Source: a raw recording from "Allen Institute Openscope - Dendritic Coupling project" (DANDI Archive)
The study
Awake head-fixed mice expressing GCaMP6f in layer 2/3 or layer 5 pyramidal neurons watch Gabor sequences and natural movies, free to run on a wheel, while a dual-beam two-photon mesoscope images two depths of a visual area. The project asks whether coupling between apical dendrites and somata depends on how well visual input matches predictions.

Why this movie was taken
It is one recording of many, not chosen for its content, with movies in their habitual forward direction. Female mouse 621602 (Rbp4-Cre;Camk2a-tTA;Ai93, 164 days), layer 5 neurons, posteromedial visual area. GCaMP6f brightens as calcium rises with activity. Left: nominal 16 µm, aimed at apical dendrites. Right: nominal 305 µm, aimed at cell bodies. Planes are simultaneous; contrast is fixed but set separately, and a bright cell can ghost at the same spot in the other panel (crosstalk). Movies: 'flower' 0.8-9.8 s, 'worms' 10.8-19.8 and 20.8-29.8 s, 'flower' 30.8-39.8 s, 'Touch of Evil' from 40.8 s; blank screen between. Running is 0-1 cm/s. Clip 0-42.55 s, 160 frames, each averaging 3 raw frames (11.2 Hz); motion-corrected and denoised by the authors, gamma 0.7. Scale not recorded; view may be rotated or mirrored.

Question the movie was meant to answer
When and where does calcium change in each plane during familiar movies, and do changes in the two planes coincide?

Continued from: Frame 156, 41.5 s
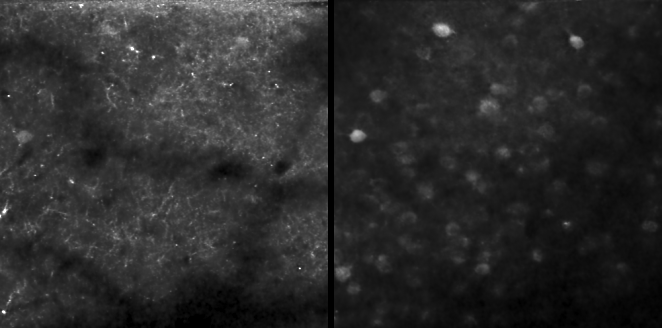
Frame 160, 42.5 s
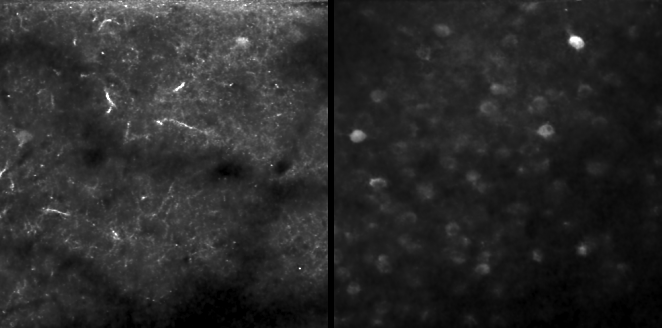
Layer 5 tufts enter another widespread active episode 1.2-1.7 s into "Touch of Evil", after the first response group clears. The earlier edge branches and upper spots are nearly gone by 41.7 s, and one bright soma fades by 42.0 s. A ring-shaped soma then brightens, while the soma that burst at 39.6 s surges to a peak near 42.3 s; both begin to dim as two others appear by 42.5 s. Faint tuft branches at 42.0 s strengthen, with thick and long segments joining only by 42.5 s. Somatic activity therefore precedes the strongest tuft signal here, so back-propagation or delayed input could explain it; no trunk links them.

The surging soma's tuft-plane patch rises and dims with it, as crosstalk would. A patch matching the ring-shaped soma near the tip of the long branch is also suspect, but the branch itself is not.

Several of these branches, including the angled one, also lit at 12.6 s in "worms" and 32.4 s in the second "flower", each time with this ring-shaped soma, whereas the thick and long segments are new. At 12.6 s the branches rose first, so the order is not fixed. Recruitment by three different movies suggests a general onset or arousal signal rather than image content.

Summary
Layer 5 pyramidal neurons receive feedback on tufts in layer 1 and fire from deep somata. GCaMP6f reports calcium in both. Through the movie, small, changing sets of somata fired in overlapping succession, rising within one or two samples and usually losing half their signal in 0.2-0.9 s. Thin tuft segments flared and usually faded faster. The soma that was saturated at 0 s declined for about 15 s, then burst again at 34 and 36 s. A different soma burst repeatedly (9.4, 12.6, 17.9, 21.7, 39.9, 42.3 s). Tuft episodes appeared in blank gaps (10.7, 20.3 s) and 1-2 s after several movie onsets (12.6, 23.0, 32.4, 42.5 s); those at 12.6, 32.4 and 42.5 s shared branches, under three different movies. Three somata burst together at 17.9 s; only one returned at the matching point of the second "worms". Strong bursts sometimes filled proximal dendrites, consistent with back-propagation.

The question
Partly answered. Calcium changes throughout movies and blanks: in scattered tuft segments superficially and in individual somata below. Some changes clearly coincide. Edge branches brightened with one soma at 7.5, 10.7, 28.4, 31.1 and 37.2 s and more weakly at 26.8 and 41.0 s, and the same pair covaried in another session of this mouse. Three thin segments rose with another soma at 19.6, 22.8 and 31.1 s and were fading with it at 0 s. A compact segment flared with a third soma's two bursts. These branches lie away from their soma's position, so soma-shaped crosstalk cannot explain them; no trunk is visible, so shared input is not excluded. Other changes do not coincide: four somata rose at 34.3 s over a nearly silent tuft, and tuft flared near 38.0 s with little somatic activity. Order varies. In V1, nearly all tuft events accompany somatic ones, while about 40% of somatic events fade before the distal tuft (PMC6974354); tuft-only events here may simply belong to somata outside the deep view. Repeated showings were no more alike than different movies, so no event-by-event visual timing was found. Field-wide brightness steps about 4 s into each full movie were no weaker over vessels than tissue and are not calcium.

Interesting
1. One group of branches, with one soma, was recruited 1-2 s after the onsets of "worms", "flower" and "Touch of Evil", but not the second "worms". It could be a recurring network state, arousal or a movie-transition signal. The recurrence is clear; the cause is low confidence with so few onsets. Average across many onsets, including randomly timed or omitted ones, with pupil tracking.

2. One soma bursts repeatedly (9.4, 12.6, 17.9, 21.7, 39.9, 42.3 s) with no consistent tuft partner beyond its crosstalk patch, whereas others have reliable ones. Its spikes may fail to invade the tuft, or its tuft may lie outside the plane. I am confident of the bursts, not the cause. Trace its trunk with a structural stack, then image its tuft during somatic stimulation.

3. The soma brightest at the start took 2-3 s to lose half its signal at first, but only about 1 s after its 36 s burst. A fixed clearance defect would slow both, so prolonged firing is likelier for the first decline. It still looked filled when dim, while many neighbours were rings, so nuclear indicator remains possible. Use unsaturated imaging with targeted electrical recording, then stain for nuclear GCaMP.

